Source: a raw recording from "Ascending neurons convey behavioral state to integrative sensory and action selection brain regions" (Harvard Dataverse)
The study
A screen of ascending neurons, which project from the ventral nerve cord to the brain in adult Drosophila. Axons were imaged by two-photon microscopy in the neck connective while tethered flies behaved on a ball.

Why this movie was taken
It represents one of 50 driver lines; different lines label different neurons and are not controls for each other. SS31219 split-Gal4 drives OpGCaMP6f (cyan, calcium) and tdTomato (red, activity-independent) in an adult female; overlap looks whitish. Top: side camera, fly facing right, scale unknown. Bottom: synchronized cross-section of axons, about 0.14 µm/pixel horizontally, vertical scale unknown. White outlines and magenta numbers 0, 1 and 2 are burned-in axon ROI marks that can hide signal; one ROI may hold several axons. There are 300 frames at 30 frames/s (0 to 9.97 s); the two-photon image updates only about 4.3 times/s. No CO2 puff is recorded. This is seconds 35-45 of a compressed 150 s composite, picked automatically from fluorescence traces, cropped and shrunk. The rendering is noisy and is not dF/F, so small calcium changes may be hidden; black or warped margins are probably padding or motion correction. The fastest leg steps are barely resolved.

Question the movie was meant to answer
What does the fly do, and does fluorescence in the marked axons change in relation to its behaviour?

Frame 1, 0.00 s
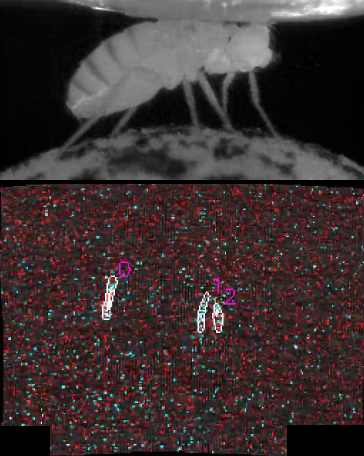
This adult female Drosophila walks, rests or grooms using leg motor circuits in her ventral nerve cord, the fly's counterpart of a spinal cord. Ascending neurons there send axons through the neck connective to the brain, and other work indicates that many of them report what the body is doing, such as walking, resting or grooming, which the brain could use to interpret sensory input and choose the next action. SS31219 labels a small subset, cut across in the neck as three marked axon regions, one well apart from a neighbouring pair. When these axons fire, calcium enters and OpGCaMP6f brightens, whereas tdTomato should stay steady and so exposes tissue movement. OpGCaMP6f also decays more slowly than individual leg steps, so the axons can reveal a behavioural bout more readily than single strides.

The fly now supports herself with her legs planted on the ball, hind legs stretched back beneath the abdomen, and none is clearly lifted to swing or groom. That fits quiet standing, but a single frame cannot exclude a pause within walking. Both reporters are sparse in the axons and barely exceed the surrounding noise, so no strong calcium elevation is evident; this is probably a low-activity baseline, though weak activity could be hidden.

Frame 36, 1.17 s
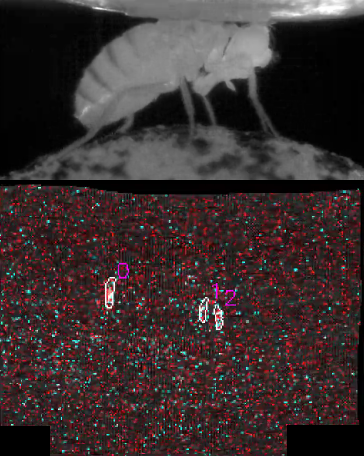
The fly has walked forward and then stopped, so the opening posture is better read as a stance within a bout than as quiet standing. Her legs push the ball surface toward her tail, briskly until about 0.4 s and slowly until about 0.87 s, while forelegs reach ahead at 0.07 and 0.40 s; from 0.9 s the ball is still. Leg circuits in the ventral nerve cord probably drive these swing and stance phases, with descending commands from the brain likely controlling starting and stopping.

She also extends her proboscis twice, briefly at about 0.47 to 0.60 s while still stepping, and again from 1.03 s, when she has stopped and holds it out. Its rounded tip drops below the head and the maxillary palps stand free in front of it, as expected when the rostrum swings ventrally out of the head (PMC7316511). Its motor neurons lie in the brain, so a head motor program is running beside the walk-halt switch; no food is visible, so the trigger is unknown. From about 1.07 s her abdomen tip also starts to sink.

The marked axons show no lasting OpGCaMP6f rise across walking, halting or proboscis extension. Region 1 looks brighter in the image from 0.67 s, but this fades by the next one. Strong activity tied to any of these therefore seems unlikely here, though weak signals could be hidden.

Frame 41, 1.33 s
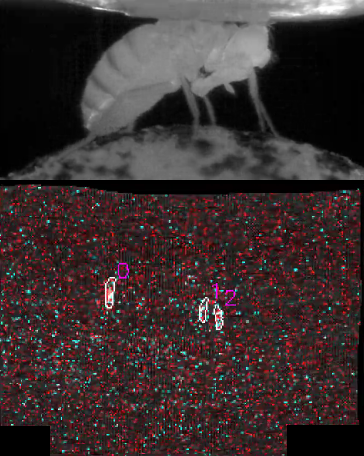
The fly stands still with her proboscis held out and keeps bending her abdomen downward, its tip curling toward the ball while the ball surface stays nearly motionless. Ventral abdominal muscles probably drive the bend, commanded by motor neurons in the abdominal part of the ventral nerve cord, whereas the proboscis is driven from the brain. The two movements began almost together and now progress together, which suggests a shared drive or a common postural effort, though one episode cannot show this. Her hind legs remain on the ball as the abdomen lowers, and the middle and front legs shift only slightly, so this is not a stride. It may be a postural adjustment or egg-laying-like bending; no hind-leg rubbing or egg is visible.

The proboscis now points down and back toward the thorax, with the palps projecting as a small separate tip, and both forelegs stay on the ball, so she is not grooming her head.

The axon image does not refresh during this interval, so the unchanged OpGCaMP6f cannot tell whether these neurons respond to the bend or to the proboscis.

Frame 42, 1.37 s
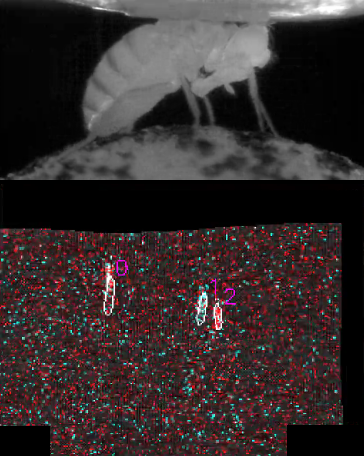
The fly holds her curled-abdomen posture with the proboscis still fully out and all visible legs planted, so the bend has reached a brief plateau. This is the first fresh axon image since most of the bending took place. The axons needed a much larger motion correction, as the shifted black margins suggest, so the neck connective has probably been displaced. Abdominal contraction could push haemolymph or pull on the nerve cord, and an extended proboscis could pull on tissue at the head end of the neck, so either movement is a plausible cause and the frames cannot separate them.

Axon region 1 now contains more OpGCaMP6f than tdTomato, while its neighbour, region 2, shows mainly tdTomato. Region 0 gains signal in both reporters at and just beyond its upper end, which points to tissue movement rather than firing. Region 1 is no brighter than it was in the image from 0.67 s, when her abdomen was not bent, so it remains only a weak candidate for a response. If it is responding, the indicator's slow decay should keep it bright over the next images.

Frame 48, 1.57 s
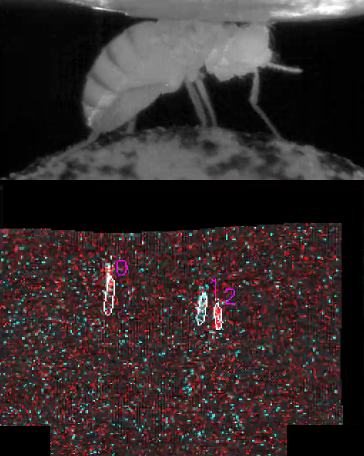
The fly leaves her standing plateau: she retracts her proboscis, begins to lift her abdomen and starts what looks like a backward push. The proboscis folds in from about 1.47 s and is nearly stowed by 1.57 s, while the abdomen tip rises slightly over the same frames. The ball scarcely moves until about 1.53 s, then shifts slightly toward her head, and the planted feet of her middle legs move with it. A hind foot also emerges further forward beneath her abdomen. This is opposite to the tailward ball motion of her earlier forward walking, so leg circuits in the ventral nerve cord are probably reversing the direction of the power stroke.

Between 1.53 and 1.57 s one foreleg lifts, unfolds and stretches out ahead of her head while another stays on the ball. The leg may be completing a backward step or reaching; it does not touch the head, so grooming is not shown. One small push cannot establish sustained backward walking, but head, abdomen and legs changing within a tenth of a second suggests a common switch of state.

The axon image has not refreshed, so region 1's unchanged OpGCaMP6f is not evidence of a lasting calcium rise, nor does it show whether these neurons respond to these movements.

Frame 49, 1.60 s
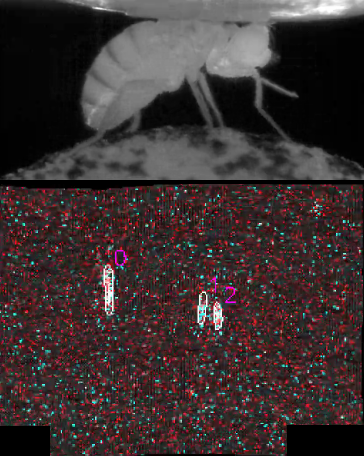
The fly continues her backward push, and the planted feet of her front, middle and hind legs all shift toward her head together with the ball surface. Several legs moving together strengthens the case for a reversed power stroke, probably coordinated across leg circuits in the ventral nerve cord; in other work, moonwalker descending neurons in the brain can impose such a reversal (PMC7710706), though nothing here reports them. Her raised foreleg swings down from its nearly horizontal reach but has not landed, as expected if it is finishing a step. Her proboscis is stowed and her abdomen has recovered about half of its bend.

The axon image has now refreshed, and the large motion correction is mostly gone, so the neck connective has probably returned near its earlier position. Its return accompanies both the proboscis retraction and the partial unbending, so either could have displaced it.

Region 1 keeps some OpGCaMP6f, now patchy and mixed with tdTomato in its lower part, and region 2 gains a little alongside tdTomato. Neither exceeds the flicker seen while she was walking before the bend, so a calcium response to the bend, the proboscis or the push is not shown.

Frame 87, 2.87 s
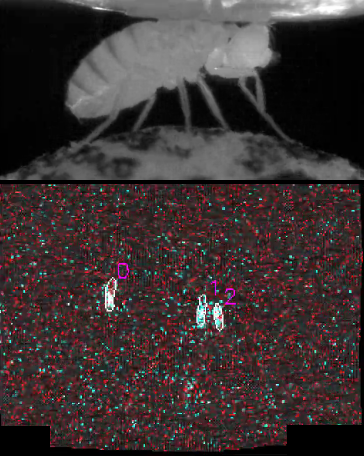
The fly ends her brief backward push, straightens her abdomen and returns to brisk forward walking, now mixed with turns. The ball still moves toward her head at 1.63 to 1.67 s and again, more slowly, from 1.73 to 1.83 s, and her abdomen is back to its resting height by about 1.9 s. From 1.83 to 2.0 s the ball's near face keeps moving headward while its crown moves tailward, so the ball spins about the vertical: she is pivoting toward the side that faces the camera as forward propulsion returns. From 2.0 s the whole surface runs tailward, fastest near 2.37 s, with a second, smaller turn toward the camera at 2.5 to 2.63 s before she walks straight on. Forelegs reach ahead repeatedly and a hind foot lifts behind her near 2.67 s. Restored forward drive to the leg circuits, unequal on the two sides, could explain both.

Region 1 has lost most of its OpGCaMP6f by the image of 1.83 s, which weakens the idea of a response to the bend. In the image of 2.77 s it is the richest in OpGCaMP6f so far, region 2 has begun to rise, and region 0 is slightly up as well. The axons may be responding to walking, but the rise follows the resumption of walking by most of a second and needs to persist.

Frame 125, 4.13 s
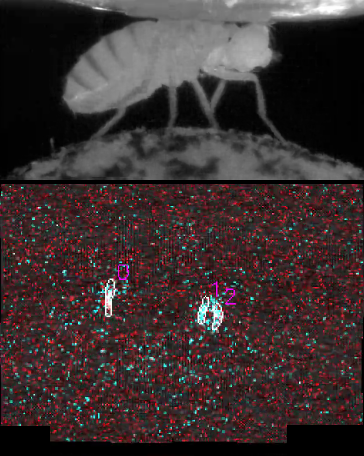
The fly sustains walking, but in bursts, with short near-halts around 2.9 and 3.3 s and repeated turns away from the camera. Her hind legs alternate between being gathered beside the middle legs (3.30 to 3.50 s) and stretched back, and forelegs reach ahead or above the head near 3.07 and 3.97 s. At 3.0 to 3.17 s and 3.5 to 3.67 s the ball's near face runs tailward faster than its crown, as expected when the fly rotates on it; in other work flies steer by shortening strides on the inside of a turn and lengthening them on the outside (PMC12778575). Near 3.6 s both forelegs fold with their feet carried back on the ball beneath the head; this looks like late stance in a sharp turn, not rubbing. She also begins to carry her abdomen higher, the reverse of the earlier bend.

All three axon regions now hold more OpGCaMP6f than before she resumed walking, in successive images to 3.93 s. Regions 1 and 2 roughly double their excess over tdTomato; region 0 rises too, less obviously because its tdTomato is strong. tdTomato itself does not rise, so this is hard to explain by tissue drifting into view and makes raised calcium in the axons likely. It accompanies vigorous walking, but turning and the raised abdomen arrive with it, so the movie cannot yet say which matters.

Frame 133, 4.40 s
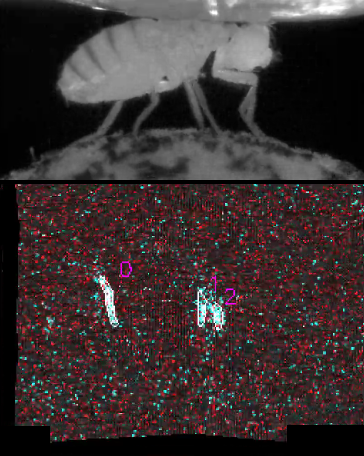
The fly pauses for about a tenth of a second and then creeps forward again while repositioning her body and legs. The ball stands nearly still from 4.20 to 4.27 s and then slides slowly tailward to 4.40 s. From 4.17 to 4.23 s a foreleg rises ahead of her face, and it is down again by 4.27 s without visibly rubbing the head, so this looks more like a reach or step than grooming. The forelegs then draw closer together on the ball, a leg beneath the abdomen shifts tailward and the abdomen lifts. Circuits in the ventral nerve cord are probably adjusting posture between two bursts of stepping.

Regions 1 and 2 stay rich in OpGCaMP6f in the fresh images at 4.17 and 4.40 s. This supports raised calcium in the pair, and so brief a pause could not show whether it falls at rest, given the indicator's decay. Region 0 enlarges by 4.40 s in both reporters, just as all three axons slant and the motion correction shifts sideways. The neck connective has probably moved with the body, so this extra gain is not clear evidence of firing beyond the level region 0 had already reached.

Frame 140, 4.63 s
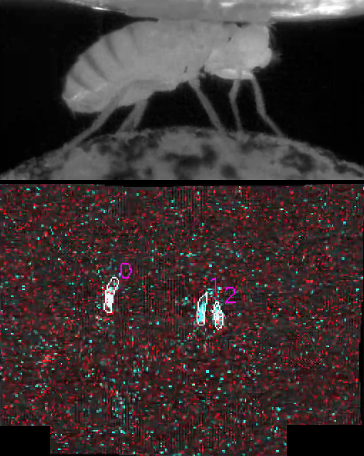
The fly turns sharply toward the side facing the camera and then walks forward again. Between 4.43 and 4.53 s the ball's near face slides toward her head, while a middle-leg foot planted on the crown slides steadily tailward. Opposite motion at the two heights means the ball is spinning about the vertical under her, with some forward propulsion added; the turn is roughly 30 degrees. From 4.6 s both near face and crown run tailward, as in straight walking. A foreleg reaches ahead at 4.47 s, one is raised at 4.50 s, and another reach at 4.60 s is down by 4.63 s. A hind leg stretches clear of the ball at 4.53 s and is down by the next image, too quickly to call abdominal grooming. Leg circuits on the two sides are probably being driven unequally, so that one side pulls her round before both push together.

The only fresh axon image, at 4.63 s, shows the axons no longer slanted and region 0 dimmer, supporting tissue displacement as the cause of its extra gain. Region 1 keeps abundant OpGCaMP6f, while region 2 contains more tdTomato and less OpGCaMP6f than in the previous image; with so few photons, this one image cannot link the dip to the turn.

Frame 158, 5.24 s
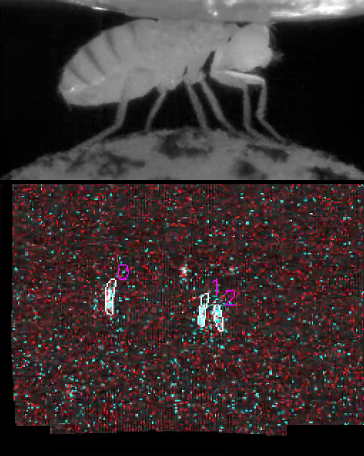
The fly keeps walking forward, veers away from the camera near 4.9 to 5.0 s, nearly stops at 5.07 to 5.17 s, and then pushes off again. The ball's near face outruns its crown in the first phase, as expected in a turn, then the whole surface barely shifts and finally runs tailward by 5.24 s, while her middle and hind legs alternately gather and stretch back. A foreleg reaches well ahead at 4.93 s, and one is raised in front of and above her head at 5.04 s. Both are on the ball by 5.24 s, with no rubbing of the head visible. This is probably an exaggerated swing or a search for a foothold, combined with continuing walking drive in the leg circuits.

Regions 1 and 2 still contain OpGCaMP6f in the fresh images at 4.87 and 5.10 s, and region 2 is richer again, so its recent dip was probably noise. This fits calcium staying raised through walking. However, a small spot carrying both reporters appears above the pair in the later image as the motion correction shifts, suggesting that tissue has moved into the imaging plane. Region 0 also keeps OpGCaMP6f in excess of tdTomato in both images, above its level before the fly resumed walking, so it probably shares the rise.

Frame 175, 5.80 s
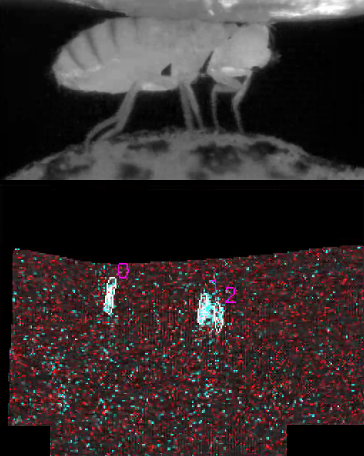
The fly finishes a fast turn away from the camera, gathers her legs and then pushes with them together, raising her abdomen. From 5.24 to 5.30 s the ball's near face runs tailward much faster than its crown, one of the quickest turns so far; it briefly reverses near 5.37 to 5.43 s and then only creeps until about 5.67 s. Forelegs reach out ahead at 5.30 s and again at 5.37 to 5.40 s without touching the head, while her hind legs come in from a stretched position and end close together beneath her. From about 5.70 to 5.80 s all visible legs appear planted, and the two hind feet slide tailward side by side with the ball, as do the middle feet. This differs from alternating stepping; leg circuits in the ventral nerve cord are probably driving extension on both sides at once, perhaps to readjust posture.

Regions 1 and 2 keep OpGCaMP6f, although region 2 is leaner at 5.57 s. At 5.80 s the pair becomes brighter, but no brighter than at 4.17 to 4.40 s. The signal spills past region 1's outline as the motion correction makes its largest jump, so displaced tissue probably contributes. Because this jump accompanies the highest lift of the abdomen, and an earlier one accompanied the downward bend, large abdominal movements in either direction probably displace the neck connective. Region 0 stays OpGCaMP6f-rich.

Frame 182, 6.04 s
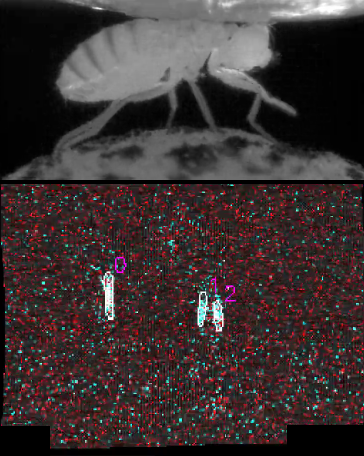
The fly finishes her two-sided push and restarts stepping from the front, with her forelegs swinging one after the other while both hind legs stay stretched back on the ball. The ball moves tailward mainly at 5.87 to 5.90 s and then nearly stops. One foreleg reaches ahead at 5.87 s and lands by 5.93 s; the other then swings forward, a foreleg rises in front of the head at 6.00 s, and it is coming down at 6.04 s. A middle leg is planted further forward by then. Leg circuits in the ventral nerve cord are therefore probably driving the segments partly independently, rather than in a regular tripod. The high foreleg touches nothing visible, so reaching is likelier than grooming.

Her abdomen sinks, and the only fresh axon image, at 6.04 s, shows the large motion correction gone. The pair's OpGCaMP6f has shrunk back within the outlines, so displaced tissue probably contributed to the 5.80 s brightening. Both regions still hold OpGCaMP6f, consistent with raised calcium. Region 0's outline hides much of it, but what shows around and within it still carries more OpGCaMP6f than tdTomato.

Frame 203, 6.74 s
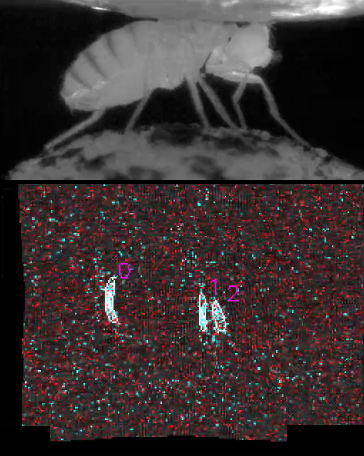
The fly returns to sustained forward walking, with stepping again involving all segments after the front-led restart. The ball travels tailward through most of the interval, steadily from about 6.2 s until just after 6.6 s. Its near face and crown keep pace, so this is the longest stretch of nearly straight walking so far. A middle leg is folded clear of the ball at 6.14 s, and by 6.27 s the stretched-back hind legs have come forward while a foreleg extends almost straight out ahead of her head. It has landed by 6.30 s, and forelegs reach out again near 6.37, 6.47 and 6.67 s, so the high reach accompanies successive steps. A hind foot lifts below the abdomen tip near 6.40 s, and hind legs are stretched back again by 6.74 s. Leg circuits in the ventral nerve cord are probably cycling swing and stance.

Regions 1 and 2 contain OpGCaMP6f in all three fresh images (6.27, 6.50 and 6.74 s). Region 1 reaches its highest level so far at 6.50 s, during this straight run, but falls back by 6.74 s, so the peak is a single image. The slant and two-reporter spot above the pair at 6.27 s indicate tissue movement. Region 0 is richer in OpGCaMP6f at 6.74 s; it bends as the correction shifts sideways, so that extra gain is uncertain.

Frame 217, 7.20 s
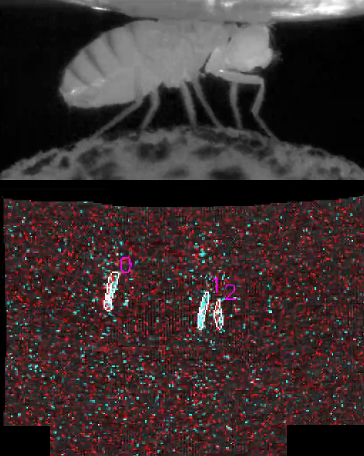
The fly interrupts her forward run to turn sharply toward the side facing the camera, then pushes forward again. The ball is almost still at 6.74 to 6.77 s; between 6.80 and 7.03 s its near face moves toward her head, fastest at about 6.93 to 7.0 s, while its crown moves much less, so she pivots by roughly 40 degrees. Two foreleg swings accompany the turn: one leg is lifted at 6.90 s, almost horizontal at 6.93 to 6.97 s and down at 7.00 s, and the next is out at 7.04 s, high at 7.07 s and down by 7.14 s; neither touches the head. A middle leg swings ahead, and from 7.07 s planted middle and front feet slide tailward with the ball. Leg circuits on the two sides are probably driven unequally during the pivot and then together, with the high reach a recurring part of her steps.

Fresh axon images come at 6.97 and 7.20 s. Region 1 retains OpGCaMP6f, while region 2 is weaker and more tdTomato-rich by 7.20 s, so the pair shows no added rise for the turn or the reaches. Region 0 also drops back toward its usual walking level, which weakens a firing interpretation of its 6.74 s gain. The spot above the pair returns, and the correction jumps without abdominal bending, so stepping or turning may also shift the connective.

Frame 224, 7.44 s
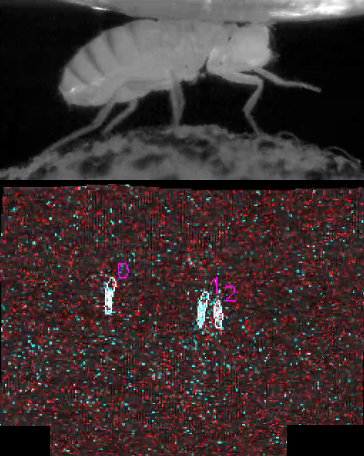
The fly reverses the direction of her turning while swinging her forelegs in quick succession. Until about 7.27 s the ball's near face moves toward her head and its crown hardly moves, the tail of a turn toward the camera. From 7.30 s the whole surface runs tailward, the near face faster than the crown at first, so she walks forward while veering the other way. A foreleg shoots out ahead of her head at 7.24 s and is on the ball by 7.27 s. By 7.34 s a foreleg is out again, probably the opposite one, because the foot that has just landed seems to stay planted and slide tailward. The raised leg dips but is still in the air at 7.44 s, touching neither head nor ball, so it again looks like an exaggerated swing or search for a foothold. A middle foot is carried back and the hind legs extend, as expected of power strokes driven by ventral nerve cord circuits.

The only fresh axon image, at 7.44 s, shows most of the motion correction gone and the spot above the pair absent, supporting transient tissue displacement. Regions 1 and 2 both contain OpGCaMP6f, so region 2's recent dip was brief. Region 0 also shows OpGCaMP6f, mixed with tdTomato, at about its usual level during walking.

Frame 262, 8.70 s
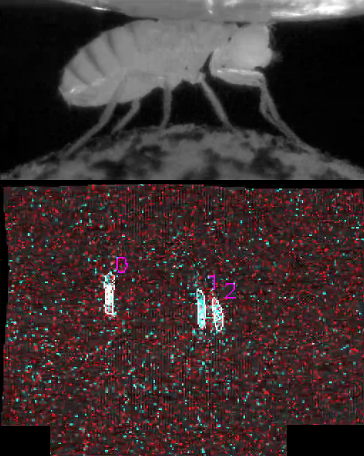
The fly keeps walking forward but zigzags, with short turns toward the camera near 7.5 to 7.6 s and 8.0 to 8.1 s and faster turns away between them. In the first kind the ball's near face moves toward her head while its crown lags or slides back; in the second the near face outruns the crown tailward. Unequal drive to the leg circuits of the two sides could produce this steering. Her hind legs are stretched back at 7.64 s, drawn in by 7.87 s, far apart at 8.27 s, gathered together at 8.50 s and extended again by 8.70 s. Foreleg reaches come one after another, each lasting about a tenth of a second or less: among others near 7.50, 7.63, 7.73, 7.87, 8.10, 8.23 and 8.50 s, with legs back on the ball in between. They therefore belong to successive swings rather than one prolonged reach, and no head rubbing appears.

Region 1 stays rich in OpGCaMP6f in all five fresh images, while region 2 is more mixed. This supports calcium staying raised through walking, without rising at each reach or turn. Region 0 holds a moderate OpGCaMP6f level with some variation. A bright patch at the field's edge in the image of 7.64 s, along with the shifted correction, suggests displaced tissue. Without a longer rest, walking dependence remains untested.

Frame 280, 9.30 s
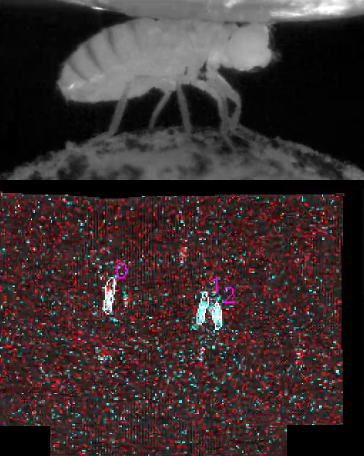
The fly swings through a fast turn away from the camera, makes a second brief backward push and then resumes turning and pushing forward. From about 8.87 to 8.97 s the ball's near face runs tailward faster than its crown. Between 9.03 and 9.10 s the whole surface, crown and near face alike, slides toward her head at about the speed of the backward push at 1.60 s, and a planted front foot drifts with it. This time the abdomen does not curl and the proboscis stays in, so backward pushing does not require either. A foreleg extends almost horizontally at 8.90 s, and one rises to eye height at 9.10 s, pointing away from her head; contact with the far side of the head cannot be excluded. A hind foot lifts beneath the abdomen tip at 9.00 s, and both hind legs are gathered forward during the push. The ball then travels tailward to 9.30 s, again fastest on its near face, as ventral nerve cord circuits return to forward stepping with a turn.

Regions 1 and 2 retain OpGCaMP6f in fresh images at 8.83, 9.07 and 9.30 s, and region 2 is richest last. However, signal spills past the outlines as the axons slant, the two-reporter spot returns and the correction jumps, so tissue displacement could explain that increase. Region 0 is OpGCaMP6f-rich at 8.83 and 9.07 s but dims by 9.30 s, with no clear match to any one movement.

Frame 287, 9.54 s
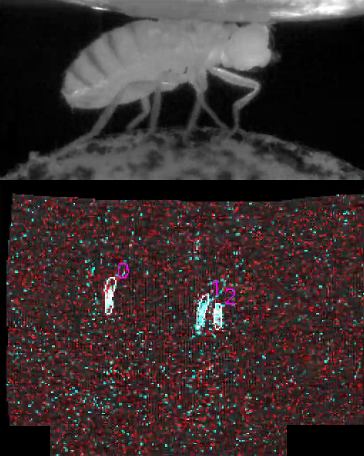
The fly finishes a turning power stroke and then nearly stops while a foreleg steps forward. Until about 9.37 s her planted hind and middle feet slide tailward with the ball, whose near face outruns its crown, so much of this sweep rotates her away from the camera. A hind leg is left stretched well back. One foreleg meanwhile folds, its foot drawn up across the other foreleg, then swings ahead. By 9.47 s its femur is almost horizontal below the head while its foot appears to reach the ball. The ball then barely moves through 9.54 s and the legs hold their positions. Ventral nerve cord circuits have probably completed a foreleg swing, giving a short pause between pushes; the crossing forelegs do not stay together or rub, so nothing shows grooming.

The only fresh axon image, at 9.54 s, shows the axons less slanted and the motion correction shifted the opposite way. Region 2 loses some of its OpGCaMP6f spill and looks more mixed, supporting displacement as part of its 9.30 s brightening. Region 1 is OpGCaMP6f-rich, still extending below its outline, so raised calcium remains plausible. Region 0 shows both reporters at a modest level. This pause is too brief to test whether calcium falls at rest.

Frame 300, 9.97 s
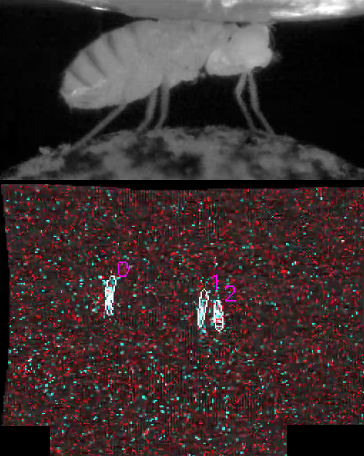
The fly makes her largest turn of the movie and then ends by walking forward while turning back the other way. From about 9.57 to 9.77 s the ball's near face sweeps toward her head much faster than its crown, in the proportion expected for a ball spinning about the vertical, so she pivots by roughly 70 degrees toward the side facing the camera with almost no forward progress. By 9.67 s both forelegs are planted ahead of her. At 9.74 s one is raised in front of her face without touching it while a middle leg swings forward off the ball; both have landed by 9.84 s. A foreleg, perhaps the opposite one, reaches out again at 9.90 s and is down by 9.97 s. Between 9.84 and 9.97 s the planted middle and front feet slide tailward with the ball, whose near face now outruns the crown. Circuits in the ventral nerve cord have probably gone from driving the two sides unequally in a pivot back to forward stance pushes.

The only fresh axon image, late in the pivot, shows regions 1 and 2 with less OpGCaMP6f than in the previous image, though still above their level in the opening second. The drop could reflect the turn, displacement, since the motion correction jumps again, or noise, because similar dips occurred earlier. Region 0 keeps its moderate OpGCaMP6f. Raised calcium during this long walking period is therefore supported, but its cause is not isolated without a long rest for comparison.

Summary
Leg circuits in the fly's ventral nerve cord drive her walking, while ascending neurons send axons through the neck to the brain; other work indicates that many report behavioural state. OpGCaMP6f reports calcium in three marked axon regions, and tdTomato helps expose tissue movement.

The fly walked forward, slowed after about 0.4 s and stood still from 0.9 s. She extended her proboscis briefly at 0.47 to 0.60 s and again from 1.03 s to about 1.55 s, and during the second extension she curled her abdomen downward (deepest near 1.40 s). As the proboscis retracted and the abdomen rose she pushed backward (about 1.53 to 1.83 s). From about 2.0 s she walked forward for most of the time, with brief pauses (near 4.2, 5.1 and 9.5 s), a two-legged hind push (5.70 to 5.80 s), a second short backward push (9.03 to 9.10 s) and many turns in both directions, the largest about 70 degrees (9.57 to 9.77 s).

OpGCaMP6f rose in all three regions between about 2.5 and 3.2 s and mostly stayed up to the end, while tdTomato did not.

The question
The movie answers this partly. She alternates forward walking, steering, short halts and two backward pushes, with one episode of proboscis extension and abdominal bending and no confirmed grooming. Fluorescence does change: after 3.1 s the regions' OpGCaMP6f signal is about 30 to 45% above its level before 2.4 s (1.60 s compared with 5.24 s, for example), and its excess over tdTomato is roughly doubled, while tdTomato differs by less than 10%. Region 1 shows the largest rise and region 0 shares it. This makes raised calcium during vigorous walking likely. The link to walking is still only an association: the rise came once, about 0.5 to 1.2 s after brisk walking resumed, the slower first bout did not produce it, turning and a higher-held abdomen arrived together with it, and no later rest was long enough to show a fall. Single-image flicker and tissue movement are large, so no step, reach, turn, bend or proboscis extension can be tied to a response.

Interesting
First, proboscis extension and abdominal bending ran almost together during the halt and both reversed as a backward push began (1.03 to 1.83 s). A shared change of state could couple head, abdomen and legs, or the movements might coincide. The sequence is clear but happened once, and the later backward push (9.03 s) had neither, so coupling is a guess. Counting these events across long recordings, and activating backward-walking neurons while tracking abdomen and proboscis, would test it.

Second, the axons brightened with a broad change in behaviour rather than with single strides. They might report walking vigour, turning or a raised body posture. I am fairly confident of the rise, not of its cause. Long recordings with many rests, regressing calcium on forward speed, turning and abdomen height, would separate these.

Third, the axon image was displaced most at the extremes of abdominal movement, in the downward bend with the proboscis out (1.37 s) and in the highest lift (5.80 s), and less during stepping (7.20 and 9.30 s), so body movement probably shifts the neck connective. I am moderately sure. Correlating tdTomato displacement with abdomen, proboscis and leg position, and imaging flies expressing a calcium-insensitive green protein, would separate movement from calcium.

